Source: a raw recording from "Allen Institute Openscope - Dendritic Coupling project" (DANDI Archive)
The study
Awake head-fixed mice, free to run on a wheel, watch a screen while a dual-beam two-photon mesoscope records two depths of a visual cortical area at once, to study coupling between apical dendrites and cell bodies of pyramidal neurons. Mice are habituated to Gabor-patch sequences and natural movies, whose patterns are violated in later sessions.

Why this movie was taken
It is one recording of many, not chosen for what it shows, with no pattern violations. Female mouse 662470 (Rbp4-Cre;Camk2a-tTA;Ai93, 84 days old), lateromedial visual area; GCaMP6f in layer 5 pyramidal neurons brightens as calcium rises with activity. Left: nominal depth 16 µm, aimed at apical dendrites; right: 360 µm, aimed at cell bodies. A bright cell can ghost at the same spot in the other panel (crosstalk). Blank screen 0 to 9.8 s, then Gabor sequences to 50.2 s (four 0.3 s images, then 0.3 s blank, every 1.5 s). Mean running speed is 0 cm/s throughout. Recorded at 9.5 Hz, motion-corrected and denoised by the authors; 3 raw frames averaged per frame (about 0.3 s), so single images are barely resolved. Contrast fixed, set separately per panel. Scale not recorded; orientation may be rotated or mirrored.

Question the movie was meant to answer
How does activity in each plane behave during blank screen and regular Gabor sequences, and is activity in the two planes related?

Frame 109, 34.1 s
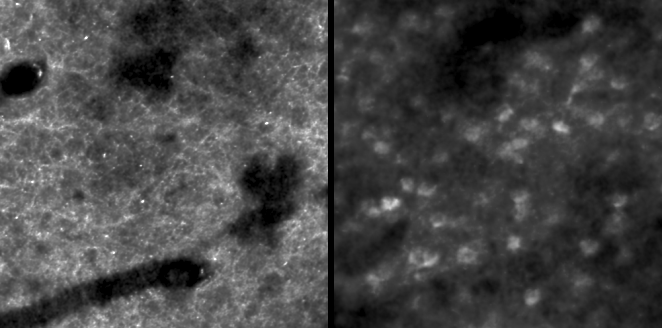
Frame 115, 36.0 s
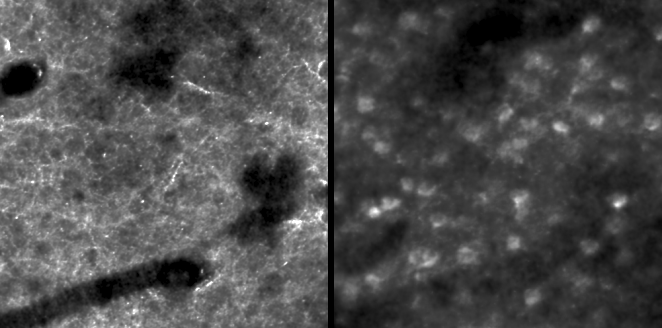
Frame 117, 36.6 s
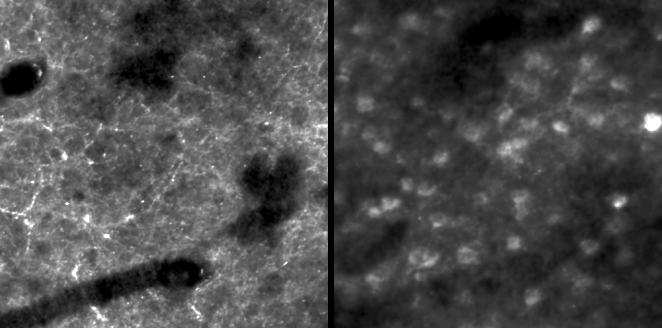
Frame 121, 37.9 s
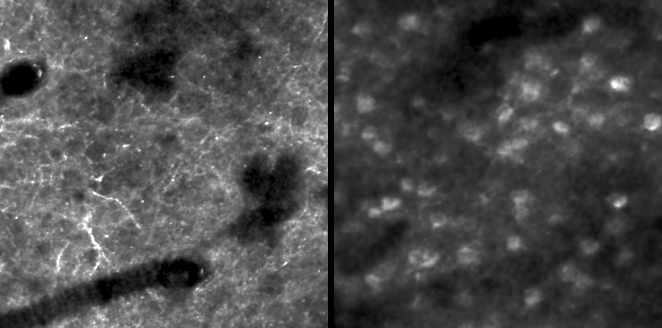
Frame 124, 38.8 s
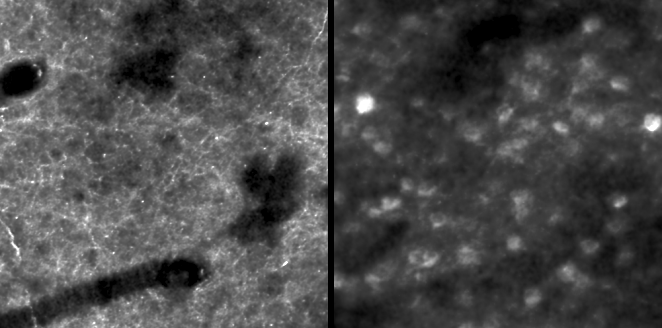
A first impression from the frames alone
Abrupt, lasting rise in layer 5 activity 24 s after Gabor onset, in a mouse that is not running. Seen: between 33.8 and 34.4 s diffuse signal rises about 20% (tuft plane) and 27% (deep plane), stays raised, and tuft flares and somatic bursts become frequent. The blank-to-Gabor transition at 9.8 s gave almost no step. Established: arousal can rise without locomotion. Inference: a spontaneous arousal or attention shift changed the gain of both compartments; hemodynamics or axial movement could contribute to the diffuse part.

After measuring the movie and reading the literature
Still mouse's visual cortex abruptly starts following stimulus
In one recording of a motionless mouse, visual cortex activity showed no clear response to a repeating on-screen pattern for 24 seconds, then rose within about a second in both the upper dendrites and the deeper cell bodies and afterwards followed the pattern's 1.5-second rhythm; why it switched is untested.

The cause of this change is untested: no pupil, eyelid or face record is available here, and there is one transition, in one movie.

The mouse sits still on its wheel throughout. Gabor sequences start at 9.8 s and the population signal hardly changes. At about 33.5 s both planes brighten together, reach most of a first peak by 34.3 s, and stay raised to the end. Relative to the display floor the rise is 20% in the tuft plane and 30% in the deep plane, close to the first reader's figures; of raw signal it is about 4% and 3%. It is over three times the next-largest step in the clip. Local events become 8 to 13 times more frequent even after correcting for brightness, and 14 of 83 deep ROIs become active against 2 before.

The first reader did not report the more telling result. Through 16 sequences before the step, the population shows no clear 1.5 s rhythm. Afterwards it does, in both planes and at the same phase, in 76 of 100 tuft tiles and 67 of 86 deep ROIs, against 19 and 20 before and 15 and 12 on the blank screen. It is present in the quietest half of the pixels. The same measure finds the rhythm from stimulus onset in another mouse, rec_15985060. Injected responses show the limit: one 0.4 times the later size would usually have been seen, one a quarter of the size often not. Weak early responses are therefore possible.

Laser gain, movement or blood volume are unlikely as the main cause, since they do not make pixels follow the stimulus; brightness scaling alone would fit a gain change, and a slow structural drift precedes the step. Crosstalk means the two planes are not fully independent.

Against a simple lasting step, the first three seconds are also bright and the signal sinks to a dip at 26.5 s, so the clip may show part of a slow fluctuation.

I infer a spontaneous rise in arousal without locomotion. Eye opening or a gaze change is the strongest rival and may accompany it. None of five other movies repeats the switch; the same mouse's V1 movie is a weak relative, not significant per cycle.

State-dependent visual coding in stationary mice is established (PMC12021030), and acetylcholine boosts layer 5 responses at rest (PMC11281783). What remains new is a single example seen at once in layer 5 tufts and somata of LM. The archived eye video, and the cycle-locking measure over the whole session, would settle it.

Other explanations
1. Eyelid or gaze: eyes closed or averted until 34 s, then open. About 0.22. For: no clear locked response for 24 s, then one. Against: the level stays up through the 0.3 s grey phase and flares appear, though tonic visual drive could do some of this. Cannot be separated from arousal without eye video; waking and eye opening may be one event.
2. Stimulus really began, or changed, near 34 s (timing-table error). About 0.05. Against: in rec_15985060 the response starts at the tabulated onset; post-step phase (0.44-0.46 cycle) agrees with that movie (0.46-0.53); in the same mouse's V1 movie the rise comes at a different delay. A whole-cycle error in this file alone is not excluded.
3. Axial or lateral movement. Under 0.05 as main cause. Lateral residuals within 0.12 px (L) and 0.18 px (R); residual motion at the cycle frequency at most 0.011 px, although it too is larger after the step. A slow structural drift in L around frames 75-95 precedes the step; its pattern correlates -0.24 (L) and -0.16 (R) with the step pattern in disjoint frames, so a small contribution to the diffuse part is possible.
4. Laser or detector gain step. Under 0.03. Block regression (slope 1.14 L, 1.08 R) fits a gain change, and puncta contrast rose about 8%, so brightness alone does not exclude it; gain-corrected event counts and stimulus locking do.
5. Haemodynamics: may add to the diffuse part. Vessel dark areas change by a few percent and not consistently.

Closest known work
Nearest: PMC12021030 (opened, passages): in stationary mice during passive image viewing, arousal cycles of several seconds raise and lower visual encoding, with pupil and delta power. Same: stationary, visual coding changes with state. Differs: spikes, averaged cycles (1401 events, 32 mice), natural images. Left as new: one single-trial example seen at once in layer 5 tuft and soma planes of area LM.
PMC11281783 (opened, passages): activating cholinergic axons in stationary mice increases layer 5 grating responses, not layer 2/3. Imposed, not spontaneous.
PMC6974354 (opened, passages): layer 5 tuft and soma signals highly coupled regardless of stimulus or running; discussion names untracked arousal in stationary periods as possible.
PMC11093384 (opened, passages): thalamic visual spiking follows pupil dynamics over seconds to minutes, also without locomotion changes.
PMC5519560 (opened, passages): neuropil visual responses and coherent stimulus-independent fluctuations in layer 2/3 V1.
PMC5105162 and PMC5883328 (search abstract only): pupil-linked neuromodulation in quiet waking; arousal effects on visual cortex.
PMC4323337, tried from memory as Reimer 2014, is not in the open collection, so untested.

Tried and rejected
Lateral motion and its periodicity: too small. Axial drift pattern against step pattern, disjoint frames: weak negative correlation only. Laser gain by block regression and puncta: not decisive alone; gain-corrected event counts still rise. Vessel area as a state marker: two vessels disagree before the step. Lag between planes: none resolvable at 0.31 s. An all-or-none claim, with locking under a quarter of its later size before the step: dropped after the injection test. The local locking test gives 14-15% positives in blank against a nominal 5%, so it is used only as a comparison. A first registration script failed and was rerun.
Could processing produce it? Three-frame averaging blurs the rhythm (under 5 samples per cycle) but equally before and after. The authors' temporal denoiser could smear the moment of change, and does not explain locking to the stimulus. The display floor clips about 2% of pixels; unclipped means give the same step. The excerpt matters: from 50 s one cannot tell a step from part of a slow fluctuation. Crosstalk between the two planes could copy part of a signal across, so the two planes are not fully independent evidence.

